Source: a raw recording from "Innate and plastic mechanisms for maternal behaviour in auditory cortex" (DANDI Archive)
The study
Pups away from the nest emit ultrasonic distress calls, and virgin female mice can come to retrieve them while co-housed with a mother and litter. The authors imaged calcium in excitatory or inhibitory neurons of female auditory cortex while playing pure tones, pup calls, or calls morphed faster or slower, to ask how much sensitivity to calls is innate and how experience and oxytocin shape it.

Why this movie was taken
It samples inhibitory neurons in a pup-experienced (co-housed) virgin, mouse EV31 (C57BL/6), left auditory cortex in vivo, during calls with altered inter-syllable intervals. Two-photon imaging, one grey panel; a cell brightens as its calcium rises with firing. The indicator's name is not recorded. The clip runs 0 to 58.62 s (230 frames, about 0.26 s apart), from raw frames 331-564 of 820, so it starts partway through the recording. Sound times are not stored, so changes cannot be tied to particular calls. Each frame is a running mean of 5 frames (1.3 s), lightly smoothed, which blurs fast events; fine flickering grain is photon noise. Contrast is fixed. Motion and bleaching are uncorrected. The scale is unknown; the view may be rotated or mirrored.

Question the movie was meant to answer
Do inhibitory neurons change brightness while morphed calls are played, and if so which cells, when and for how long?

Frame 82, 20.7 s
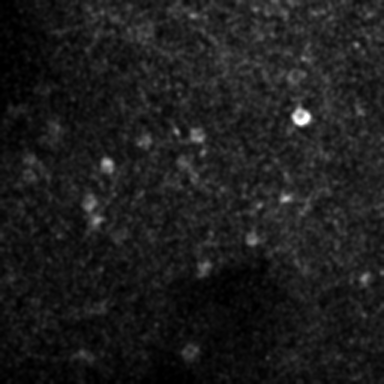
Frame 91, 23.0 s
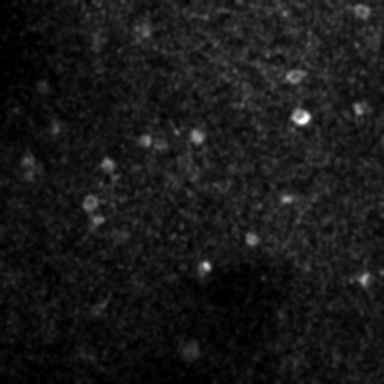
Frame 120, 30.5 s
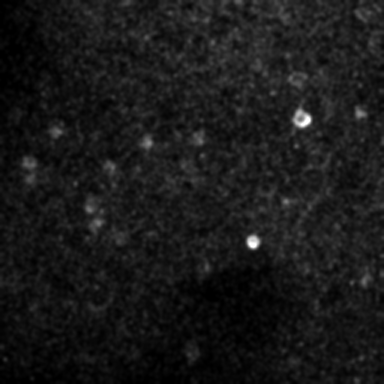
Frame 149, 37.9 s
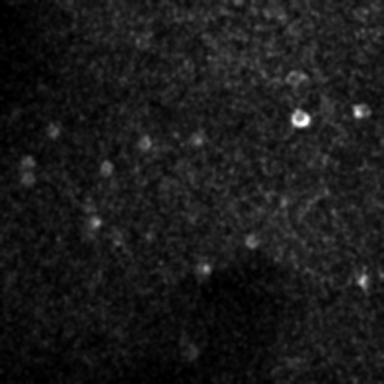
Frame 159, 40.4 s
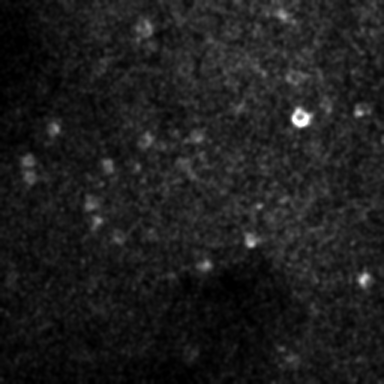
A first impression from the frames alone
One inhibitory neuron rises strongly alone and stays high for over 3 s. Frames: a dim ring at 28.4 s becomes a filled disc at 29.9 s, stays bright at 31.7 s and is the same dim ring at 33.3 s. The mesh is flat at the onset and brightens only around the second peak. Its other brightenings (9-12 and 51.5 s) coincide with the appearance of the small cell right of the angular neuron, which is not evident at 29.9-31.7 s; inference: the depth that may flatter the round neuron at those times is probably not the one sampled here, so calcium entry is the better reading. A slide at the onset still leaves some doubt.

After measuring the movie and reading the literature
One inhibitory neuron flares twice, mostly alone
In the auditory cortex of a pup-experienced mouse, one inhibitory nerve cell became at least four times brighter for about 3.6 seconds, once, in what look like two pulses; this is probably real activity rather than a focus slip, but the tissue shifted as it began and nothing ties it to a pup call.

What cannot be tested comes first: depth was never measured, and no sound or behaviour times exist. This is 1 event in 1 cell, so no claim is made about inhibitory neurons in general.

The round neuron above the dark patch really does brighten. Its soma climbs from 752 units above surround at 28.4 s to over 2200 at 29.7 s and is nearly back by 33.3 s. The display clips here, so the fourfold rise is a minimum; the unclipped rim rises about fivefold. Noise, repeated frames, surrounding mesh and running averaging cannot produce this.

Three parts of the description need correcting. First, 'stays high' is partly the 1.3 s averaging: two pulses about 2 s apart fit better. Second, the filled disc is largely clipping. Third, the cell is nearly alone only at onset, when 1 of 24 automatic regions, or 2 of 19 hand-placed ones, rise with it; 5 of 19 rise with the second pulse.

The worry about a slide is justified. The field moves about two pixels exactly as the cell rises, and 8 of 19 other regions dim by more than a quarter, which only 10% of other moments match. That favours some plane change. My radius argument also had to shrink: clipping inflates the apparent radius, so peak frames prove nothing, and three nearly unclipped frames fall between the groups.

Calcium entry still fits better. In all 6 unclipped event frames the soma has the radius of its dim mid-plane ring (6.28-6.53 px), while all 14 comparably bright frames outside the event are smaller (at most 6.06). The field stays displaced for another five seconds with the cell at baseline. Only 1 of 5 displacement episodes carries such a rise, this one. The other brightenings, near 10 s and 52 s, have a smaller profile and accompany the small neighbour, so depth may contribute there, as the first reader inferred. I put calcium entry at 80% and a depth slip as main contributor at 15%.

Events of this kind are common: 13 single-soma rises of at least threefold and 3 s across 4 of 4 other movies, 1 of them equally isolated, during pure tones. The same cell could not be followed in other EV31 movies, which show another field. The source paper could not be opened; its abstract concerns inhibitory tuning as a population. Individually varied interneuron transients are in print (PMC5030095). What is left as new is one more example: probably real, cause unknown, ordinary.

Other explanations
1. Depth slip alone or as main contributor, about 15%. For: shift and dimming of 8 of 19 regions at onset; lower background-pattern similarity in the first pulse (0.55 against mostly 0.58-0.67). Against: points b-d above. The cell's rises at frames 38-50 and 204-208 have a smaller radius (5.3-5.9) and two go with the small neighbour, so a depth contribution is plausible there, as the first reader inferred.
2. Movement- or arousal-linked real firing: a possible cause within the best explanation, undecided. For: the shift at onset. Against: no comparable rise in the other 4 of 5 displacement episodes, and displacement does not go with brightening outside the event (r=-0.26).
3. Call-evoked response: untestable, sound times absent.
4. Neuropil bleed-through, below 1%: surround changes by about 20 units against about 1500.
5. Spliced or repeated frames: none found by frame differences.
6. Averaging, display and excerpting: cannot create a fivefold rim rise; they do blur the two pulses together, clip the peak and whiten the disc. The excerpt hides whether the cell repeats in raw frames outside 331-564.
7. Photon noise: excluded by size.

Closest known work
Nearest opened: PMC5030095 (passages): two-photon GCaMP6f of single VIP, SST and PV neurons in mouse visual cortex; cells of one class differ in their responses to running. Same: individual interneuron transients. Differs: visual cortex, known class, running recorded. Left as new: nothing beyond one more example in auditory cortex.
PMC7677212 (not openable; abstract through the record): same dataset; population tuning of inhibitory cells to call tempo.
PMC6751373 (passages opened): movement changes auditory cortex spiking. Same: area, possible movement link. Differs: tone clouds, movement measured, no pup calls.
PMC7318612 (opened, search words not matched; abstract): axial motion artefacts in behaving mice, the rival explanation. Differs: synaptic imaging.
PMC4460767 (abstract only): single VIP neuron responses in visual and auditory cortex by imaging-guided patch. Differs: method, one class.

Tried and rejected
My earlier claim that soma radius through the whole event matches the mid-plane is withdrawn: clipping alone can give that radius; only the 6 unclipped frames count. Background-pattern similarity as a depth gauge: differences too small to decide, though they lean towards a plane change in the first pulse. Matching the other two EV31 fields by correlation: no match. First event detector: threshold too loose; replaced by the onset-based one. A search for a call rhythm was not run: the clip is 58 s and sound times are absent. Un-averaging is used only for the likely number of pulses.

